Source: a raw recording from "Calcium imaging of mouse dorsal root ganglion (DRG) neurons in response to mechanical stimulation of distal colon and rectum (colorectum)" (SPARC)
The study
The authors record whole DRGs ex vivo, still connected to the distal colon and rectum, while stimulating the colorectum mechanically (distension, mucosal shear) and then chemically, to characterise colorectal afferents and map their locations across thoracolumbar and lumbosacral ganglia.

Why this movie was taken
It is one of many routine recordings, not chosen for what it shows. It films the T13 DRG of a male mouse, 20 weeks, zymosan group. VGLUT2 sensory neurons express GCaMP6f (brighter when calcium rises); widefield. The stimulus, read from the file name, is fluid flow along the colorectal lining; its onset is not recorded. "Lyr2" may mean a focal layer (unsure). Top: fluorescence as deposited, reduced in size. Bottom: same field, aligned, each spot's rise over baseline relative to its surroundings (black none, white 4%), lightly smoothed; it hides field-wide changes, and focus shifts, movement or debris can light it up. Rings or crescents during shifts are probably dust. 175 frames, 0 to 34.8 s, one kept in 12, so brief events can be missed. Scale is not recorded; the record's pixel size and frame rate don't fit this file. Only a small share of the neurons serve the colon.

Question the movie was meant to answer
Do any neurons in this ganglion change their calcium signal during mucosal shear, and if so, which, when and where?

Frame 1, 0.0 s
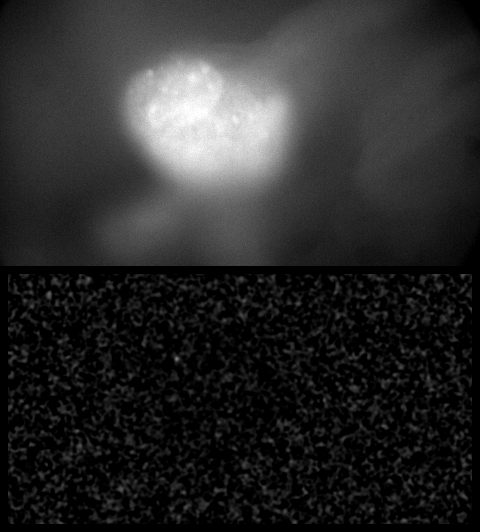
This T13 ganglion houses the cell bodies of sensory neurons, whose axons run out to peripheral targets and into the spinal cord; paler, blurred trunks leaving it are probably its roots and spinal nerve. In colorectal afferents, force on the gut wall is known to open mechanosensitive channels in the endings. Spikes travel along the axon and invade the soma, where voltage-gated calcium channels open and GCaMP6f brightens within a fraction of a second, then dims over a second or so as calcium is cleared. Flow along the lining should favour endings in or near the mucosa. Only a few cells here serve the colon, so even a real response may involve one or two somata, although zymosan inflammation can sensitise such afferents in other work.

At the start the ganglion is largely quiet. Many VGLUT2 somata give a strong resting glow, with individual cells resolved mainly in the upper lobe and others blurred together by out-of-focus light. Steady brightness reflects reporter amount, depth and resting calcium, not firing. One small spot within the upper lobe stands slightly above baseline, perhaps a neuron with spontaneous or residual calcium; one frame cannot separate that from noise or motion, nor link it to shear.

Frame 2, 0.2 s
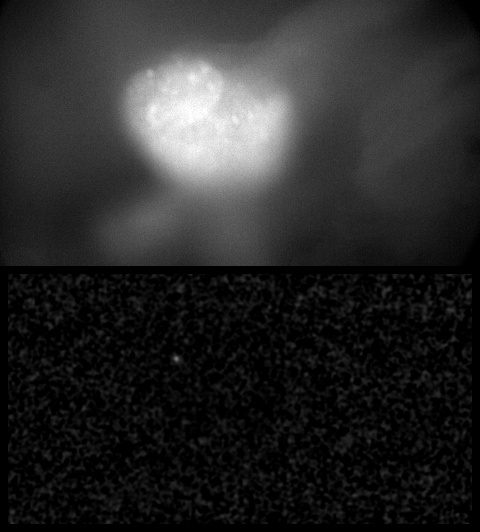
One neuron in the upper lobe probably holds its calcium slightly above baseline, while the rest of the ganglion stays quiet. The small spot noted at the start is still in the same place and stands out more clearly, while the speckle around it has faded. That persistence weakens the pure-noise reading and favours a real soma, although a small focus or position offset at a bright cell could still mimic it.

GCaMP6f dims over hundreds of milliseconds after spiking, so a signal lasting 0.2 s could be the tail of firing before the recording began, or low ongoing discharge that keeps calcium entering. Its onset was not seen, so nothing ties it to shear. No other soma rises above the background flicker. If shear is already under way, it has not recruited a visible group of neurons here; equally, flow may not have started.

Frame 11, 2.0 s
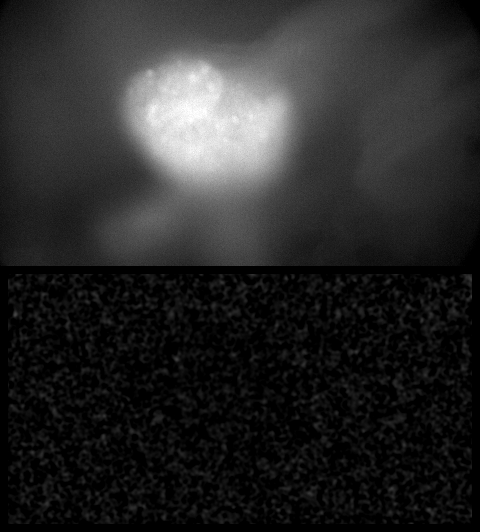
The upper-lobe neuron has probably stopped its burst and is clearing its calcium, though not all the way to baseline. Its signal holds until about 0.6 s, falls by roughly half by 1.2 s and reaches a low at 1.4 to 1.6 s. It then recovers slightly, leaving a weak spot at exactly the same place at 1.8 to 2.0 s that stands above the flicker inside the ganglion.

A smooth fall over roughly a second fits known somatic recovery: voltage-gated channels close, pumps, exchangers and internal stores remove calcium, and GCaMP6f releases its bound ions. This favours the tail of a burst, while the weak remainder suggests slow final clearance or an occasional further spike. A focus drift settling at the start is unlikely, because no neighbouring cell changes with it and the ganglion does not move.

The activity was already under way when recording began, so it could be spontaneous, and its target organ is unknown. No other soma rises, so there is still no identifiable shear response.

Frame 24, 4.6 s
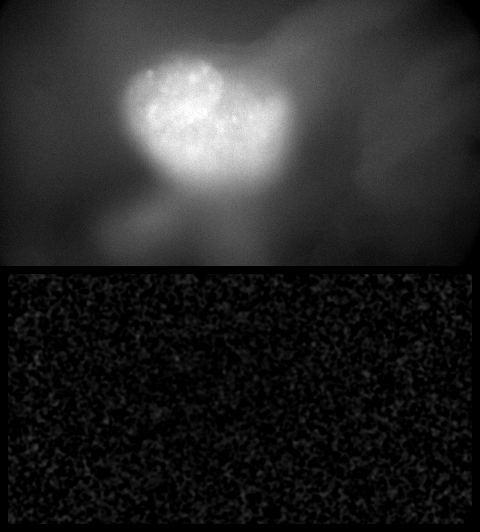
The upper-lobe neuron probably adds a few weak calcium rises between 2.0 and 4.6 s, while the rest of the ganglion shows no clear transient. Its low signal persists to about 2.8 s, sinks into the flicker from 3.0 to 4.0 s, and returns weakly from 4.2 to 4.6 s at the same spot. Each rise is less than half its opening signal. Repetition at one place over several frames makes chance flicker unlikely, and occasional single spikes would fit: each adds a small GCaMP6f step that decays before the next.

This activity says little about shear. Flow may not have begun, since the ganglion has not moved. In other work, mucosal colorectal afferents are generally silent at rest (PMC6288476), so low resting discharge may mean that this neuron belongs to another class, that inflammation has sensitised it, or that it does not serve the colon. A spike or two in a deep cell could still be missed, because out-of-focus glow dilutes a small rise. This stretch serves best as a baseline for judging later rises.

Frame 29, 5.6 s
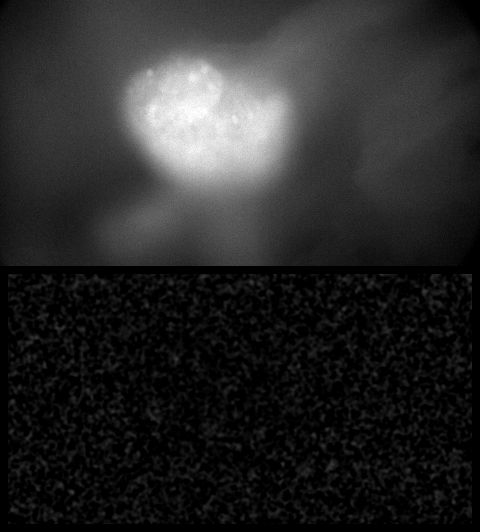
A neuron deep in the lower half of the ganglion probably gives a small calcium rise just as the tissue moves. A soft spot near the middle of that half emerges at about 4.8 s, is clearest at 5.0 s at roughly 1%, persists at 5.2 s and fades by 5.6 s. The diluted, blurred outline fits a soma below focus.

The ganglion then steps sideways between 5.0 and 5.2 s by less than a tenth of a soma width, and it stays displaced. Another shear recording of this ganglion steps at the same time, so the move may mark the start of flow, which is a guess. The spot peaks just before the step and decays while the displacement lasts, and so small a move should produce far less brightening there. A fainter patch toward the other flank flickers in the same frame, so I would not yet call this a shear response.

The upper-lobe neuron fades by 5.2 s and rises weakly again at 5.4 to 5.6 s, fitting continued sparse spikes. No soma shows a large transient.

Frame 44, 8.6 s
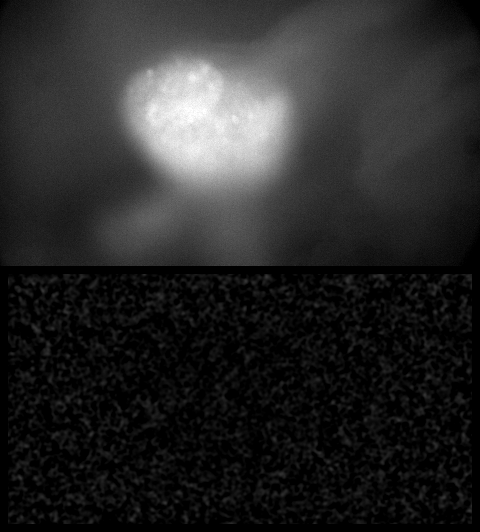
A neuron deep in the lower half of the ganglion may be firing in brief, small bursts, though the signal is weak. A soft spot near the middle of that half appears at 7.0 to 7.2 s, is clearest at 7.4 s, weakens at 7.6 s, and is near the flicker by 8.0 s. It lies where the spot near 5.0 s did, so a second rise and fall of about 1% within a second fits a few spikes followed by calcium clearance, blurred by overlying tissue.

This time the tissue is still: the ganglion keeps the position it took at 5.2 s, so a repeating shift does not explain the recurrence. A fainter patch toward the outer flank brightens with it at 7.2 s, so a slow change in out-of-focus light is not fully excluded. If flow began near 5 s, these could be early responses of one afferent, but two small events are too few to tell that from spontaneous spikes.

The upper-lobe neuron's trace is still present at 6.0 s, fades by about 6.4 s and is lost at 8.6 s, so it has fallen quiet.

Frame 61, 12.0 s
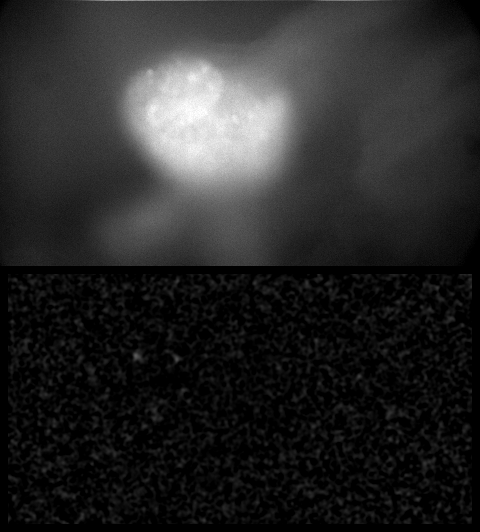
Two neurons in the upper lobe probably fire between 10 and 12 s. The mid-lobe soma, at the same spot as the one active when recording began, emerges at 10.0 to 10.2 s, peaks at 10.8 s and falls to about half by 11.4 s. That compact rise and fall fits a few spikes opening somatic calcium channels, followed by clearance. It does not return to baseline, and it climbs again at 11.8 to 12.0 s.

A second soma at the lobe's outer side, about six soma widths away, appears at 11.6 s, peaks at 11.8 s and is starting to fall at 12.0 s. At nearly 3% its rise is at least as large as the mid-lobe cell's, and a rise within 0.4 s is what spike-driven calcium entry should give.

The ganglion stays still through both events, and the strip brightening at the recording's border is confined to the outermost line and grows smoothly, so movement is a poor explanation. The mid-lobe signal is briefly crescent-shaped at 12.0 s, which is probably noise on a dim spot. With flow onset unrecorded, both could be shear responses or spontaneous firing.

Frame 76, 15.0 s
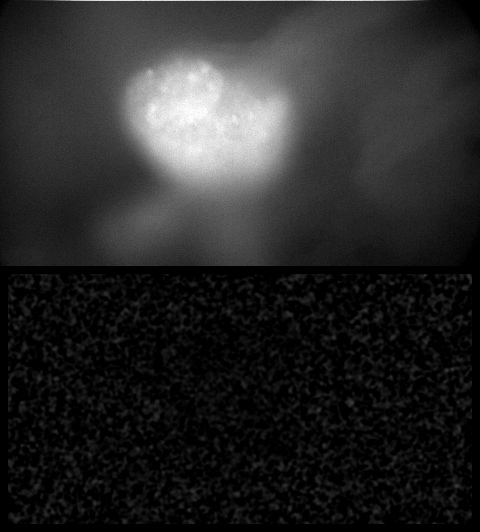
The mid-lobe neuron probably fires a second brief burst and then clears its calcium. Its signal keeps rising after 12.0 s, is strongest at 12.6 s as a compact spot, falls by nearly half by 13.0 s and is lost by about 13.6 s. That decay matches its earlier event, as expected when calcium entry stops and GCaMP6f releases its bound ions. The ganglion holds its position throughout, so movement does not account for it.

The soma at the lobe's outer side falls from its peak at 11.8 s to a trace by 12.4 to 12.6 s and is then gone. A sharp rise and a decay within about a second make it a convincing single transient, probably one or a few spikes. It ends while the mid-lobe cell is still rising, so the two are not simply driven together.

A soft patch in the lower half, toward the same flank, lingers faintly throughout and is slightly clearer at 13.6 s. It has no transient shape, so slow out-of-focus change is more likely than firing.

By 15.0 s the upper lobe is quiet again, with no sustained or group response to shear.

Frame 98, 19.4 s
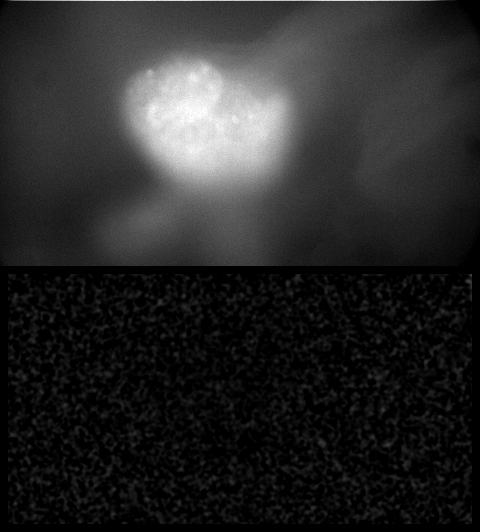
The upper lobe is nearly silent from 15.0 to 19.4 s, with no soma showing a clear calcium transient. The mid-lobe neuron gives at most a trace at 15.6 to 16.0 s and no third burst, and the outer-side soma does not fire again, so their events near 10.8 to 12.6 s look like a short cluster rather than the start of sustained discharge. Earlier transients took about a second to clear, so another of similar size should have left a mark here; a single spike or a deep cell's small rise could still be missed.

The soft patch toward the outer flank of the lower half lingers until about 18 s and then fades. A plateau that long and shapeless fits slow change in out-of-focus tissue better than firing.

If flow was already running, the cluster could be a brief, adapting response: in other work mucosal afferents answer light stroking with a short burst (PMC6288476). Its delay after the tissue step near 5 s, and the mid-lobe cell's activity before that step, leave spontaneous firing equally open. Continuous shear, if present, is not driving visible tonic firing in this focal plane.

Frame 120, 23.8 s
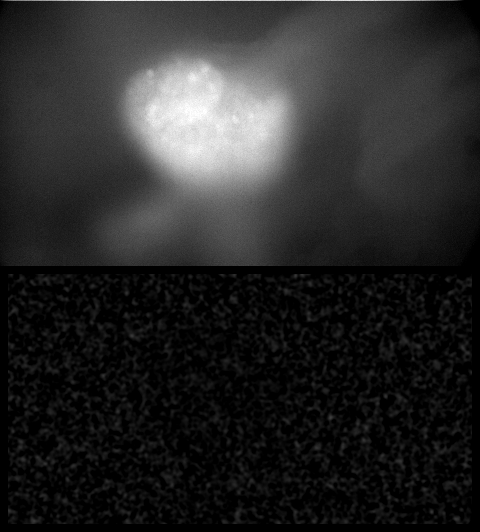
One weak signal breaks the silence between 19.4 and 23.8 s: a neuron in the upper lobe's outer flank probably fires a few spikes. A small spot emerges at about 21.4 s, is clearest at 21.8 to 22.2 s, fades by 23.0 s and is gone by 23.8 s. Its rise of under 1% over the surroundings lasts more than a second and keeps the same place, which fits slow calcium entry and clearance in a dim or deeper soma. It lies beside a cluster of bright cells, where a slight displacement could imitate a faint rise, but the ganglion moves too little and too gradually to explain its coming and going.

The mid-lobe neuron and the outer-side soma remain quiet, ten seconds after their own bursts. The strongest single-frame flicker lies over the dim tissue outside the ganglion, where few photons make the relative signal noisier.

If flow is running, most T13 neurons in focus are probably not colonic, not sensitive to this force, or already adapted. A slow rise shared by the whole ganglion would be hidden by this measure.

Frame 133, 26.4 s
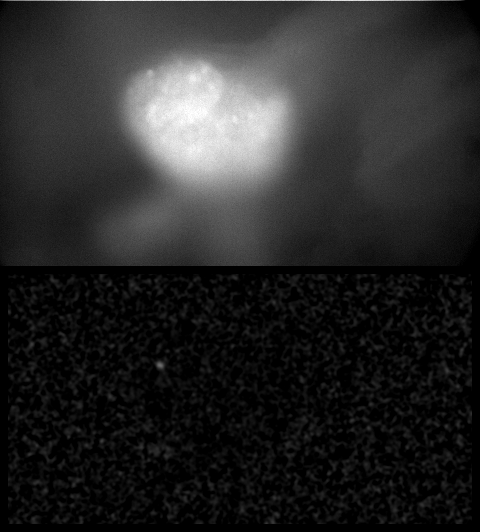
A new neuron in the upper lobe begins firing just before 26.4 s. Its soma is indistinguishable from the flicker through 26.0 s, appears at 26.2 s and stands out as a compact spot at 26.4 s. A rise within 0.4 s fits a few spikes opening somatic calcium channels and GCaMP6f binding the incoming calcium. The spot lies in the lobe's outer flank, between the mid-lobe neuron and the outer-side soma and more than two soma widths from each, so it is neither of them; this is its first clear transient.

The weaker site a couple of soma widths away, active near 22 s, is faintly raised again from about 24.2 to 25.8 s, perhaps through sparse spikes, and is back in the flicker by 26.0 s.

Faint, diffuse patches appear along the ganglion's lower margins, but the ganglion does not move or lose sharpness at 26.2 to 26.4 s, so the sharp spot is unlikely to be a shift. One cell rising alone, with flow onset unrecorded, is not yet a shear response.

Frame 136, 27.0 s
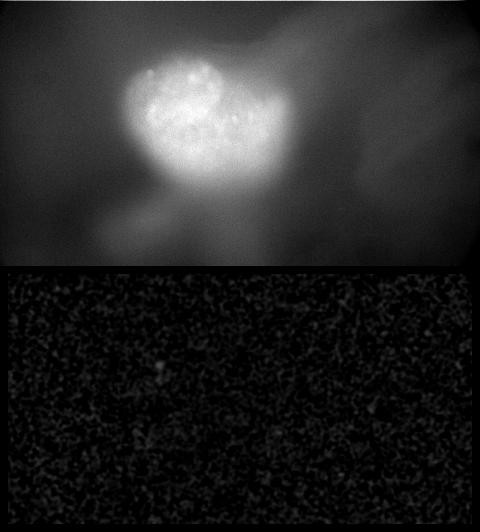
The outer-flank neuron of the upper lobe is probably clearing calcium after a brief burst. Its signal stays in one place, compact and clear at 26.4 and 26.6 s, slightly weaker at 26.8 s, and dimmer but still well above the flicker at 27.0 s. A fast rise followed by a slower fall fits spike-driven calcium entry, then removal by pumps and stores as GCaMP6f releases its calcium. The decay is not yet complete.

A much fainter spot just below it is visible from 26.6 s and persists at 27.0 s. It lies more than two soma widths away, too far to be the edge of the same cell, and matches the place that rose weakly near 22 and 25 s. It is probably a second neuron with a small rise.

The ganglion has not moved by 27.0 s, though diffuse patches along its lower margin linger and the light across the whole field begins to drop.

No wider group of neurons joins in. With flow onset unrecorded, this could be a shear response in one or two cells or spontaneous firing.

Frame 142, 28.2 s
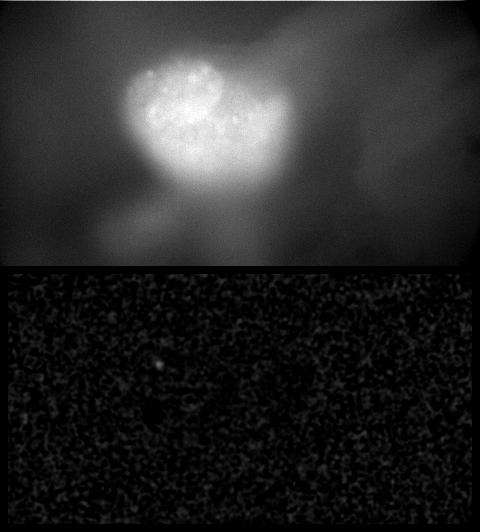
The upper-lobe neuron probably fires again before it has cleared the calcium from its first burst. Its signal is weak at 27.0 and 27.2 s, climbs at 27.4 s, is strongest around 27.6 to 27.8 s, and begins to dim by 28.2 s while still standing clear of the flicker. New spikes would reopen the soma's calcium channels on top of residual calcium, so the fall at 27.0 s was only a pause.

The ganglion steps back between 27.0 and 27.2 s, opposite to its move near 5 s and again by less than a tenth of a soma width. Another shear recording of this ganglion steps at the same moment, so flow may have stopped here, which is a guess. The soma was already active before this step and keeps climbing after it, so the move does not create its signal.

The fainter spot below it and the patches along the lower margin fade across the step, so displacement may have hidden or exaggerated them; a second active neuron stays possible. Firing that continues past a supposed stop would suit spontaneous discharge, or an after-discharge, better than a direct drive by flow.

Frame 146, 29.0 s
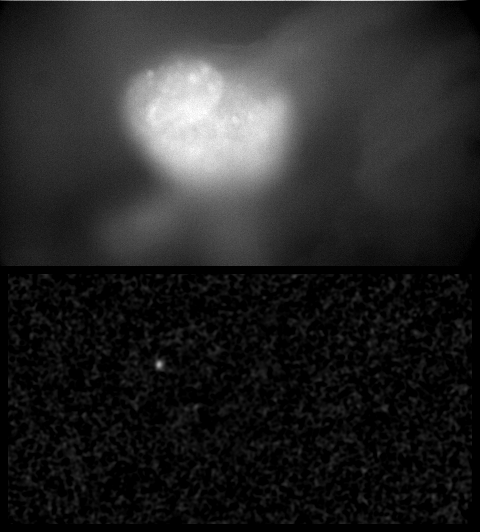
The upper-lobe neuron probably fires a further burst before its calcium has returned to baseline. Its signal dims slightly from 28.2 to 28.4 s, stays modest at 28.6 s, then climbs at 28.8 s and is clearly stronger at 29.0 s, always at the same compact spot. A slow partial fall followed by a rise within about 0.4 s fits new spikes adding calcium faster than pumps and stores can remove what remains. After about 2.8 s of repeated dips and rises, this is clustered or irregular ongoing firing, unlike the brief transients of the mid-lobe and outer-side somata earlier.

Light across the whole field drops at 28.8 s, more outside the ganglion than in it, but the tissue neither moves nor loses sharpness. Such a loss of background light can add only a trace to a soma's relative signal, so it does not explain the rise. A faint arc near the middle of the lower half at 29.0 s is too weak to call a second cell. A mechanical after-effect on one ending could sustain such firing, but so could spontaneous discharge.

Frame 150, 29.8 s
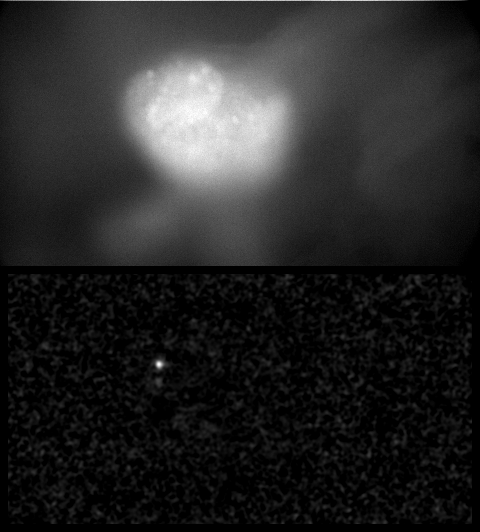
The upper-lobe neuron is probably firing repeatedly, with calcium entering its soma faster than it is cleared. Its signal builds almost continuously from 29.0 to 29.6 s and stays high at 29.8 s, fixed at one compact spot and now the strongest yet, nearly 5% above its baseline. A climb lasting over half a second suggests a train of spikes whose GCaMP6f steps add together, rather than one brief burst. In this kind of preparation a single spike usually gives about 3%, and steps begin to sum at quite low firing rates (PMC6513768). A single ending under mechanical drive could produce this, but so could spontaneous discharge.

The fainter spot just below returns at 29.4 s and is clearer at 29.8 s, where it was near 27 s. Its recurrence at one place makes a weakly active or deeper neighbour plausible. Yet background light falls over the same frames, which slightly exaggerates bright, dim-edged structures, and a soft patch in the lower half grows too, so I hold it loosely. Neither effect is large enough to produce the sharp, steadily growing main spot, and the tissue stays still.

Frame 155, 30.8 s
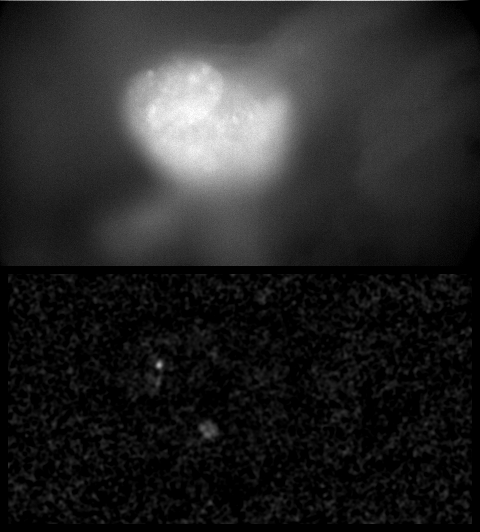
A second neuron, deep in the lower half of the ganglion, probably begins firing as the upper-lobe neuron slows. Part of the diffuse patch there gathers into a soft spot at 30.2 s, becomes distinct at 30.4 s and strengthens through 30.6 to 30.8 s. Its rounded, blurred outline fits a soma below focus, and its rise over about half a second fits calcium steps adding up during several spikes. It sits at the place of the weak spots near 5 and 7 s, which makes a real, intermittently active cell there more plausible.

The upper-lobe neuron dims from 29.8 to about 30.4 s, then levels off, so clearance probably outpaces entry before slower firing balances it. The two cells change in opposite directions while the tissue stays still, which argues against a shared shift. The faint streak below the upper neuron at 30.8 s covers the neighbouring site that was raised at 29.8 s, so it may be that cell again rather than movement.

If the step near 27.2 s marked the end of flow, this cell starts after it. Delayed or rebound firing and independent spontaneous discharge are both open.

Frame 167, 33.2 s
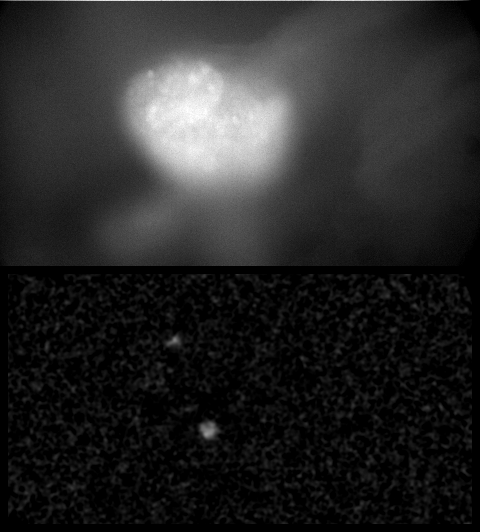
The deep lower-half neuron probably keeps firing while the first upper-lobe neuron falls quiet. The deep soma's signal pauses from 30.8 to 31.4 s, climbs in a second step to about 32.0 s, then holds through 33.2 s at the same rounded spot. Earlier transients here cleared within about a second, so a signal lasting three seconds suggests that spikes keep replacing the calcium that pumps and stores remove. The tissue stays still and equally sharp, and a move of the size seen near 27 s should hardly brighten this place, so a lasting offset is a poor explanation.

The upper-lobe neuron fades from 30.8 s to a weak spot at 32.4 s and only a trace by 33.2 s, as expected once firing stops. The fainter spot below it is clearest near 31.0 s, then fades too.

Another soma is probably starting nearer the lobe's upper edge: a faint patch from about 31.6 s dips at 32.6 s, then becomes distinct at 33.0 to 33.2 s. Its wedge shape is unusual for a soma, but nothing moves as it rises. These staggered starts could be delayed effects of shear or independent spontaneous firing.

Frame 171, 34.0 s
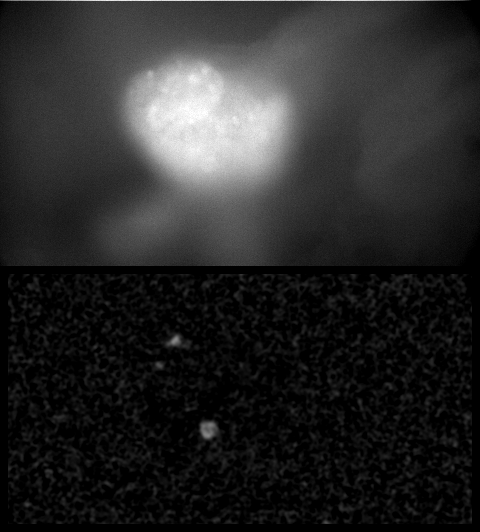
The deep lower-half neuron and the upper-lobe cell nearer the edge probably keep firing, and the edge cell now looks more like a real active soma. Its signal persists through every frame from 33.2 s and is slightly stronger by 34.0 s, as expected if spikes keep adding calcium. The light across the field recovers at 33.2 to 33.4 s without changing either signal, so the dimming did not cause them. Its wedge shape still allows some overlap with a neighbouring structure.

The deep neuron holds its plateau for about another second, but its centre dims relative to its rim at 33.8 to 34.0 s. GCaMP6f is largely kept out of the nucleus, so a cytoplasmic rim is plausible, but the centre was as bright as the rim until then, so noise is more likely.

The outer-flank neuron that peaked at 29.8 s resumes: a small spot at exactly its place emerges at 33.8 s and remains at 34.0 s, fitting a few more spikes. The rest stays quiet, so any shear-related activity involves only a few cells.

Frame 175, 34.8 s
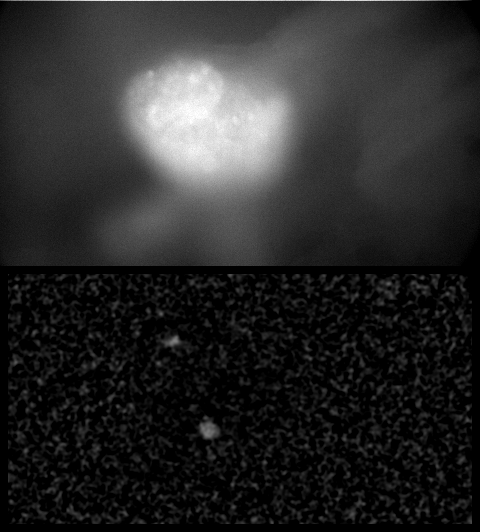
The deep lower-half neuron and the upper-lobe neuron near the edge still hold raised calcium when the recording ends, probably because continued spiking offsets clearance. The deep soma has now stayed up for more than four seconds at one place. Its dim centre fills in at 34.2 s, after only two frames, so nuclear exclusion is unlikely and noise probably made that rim. The edge neuron is nearly steady, perhaps a little weaker at the end. The outer-flank neuron stays weakly raised after its brief resumption. Flicker coarsens everywhere at 34.8 s, even outside the ganglion, so it is not neuronal.

Across the movie, four upper-lobe somata probably changed their calcium, with a weaker fifth beside the outer-flank neuron, and so did one deep cell. The mid-lobe and outer-side cells fired early, and the largest and longest signals came after 26 s at staggered times. If the tissue steps near 5.2 and 27.2 s mark flow starting and stopping, much of that late activity falls at or after the end of flow. Without a recorded onset, repeat trials in this layer or a colonic label, spontaneous firing remains possible. Neither sustained signal's recovery was recorded.

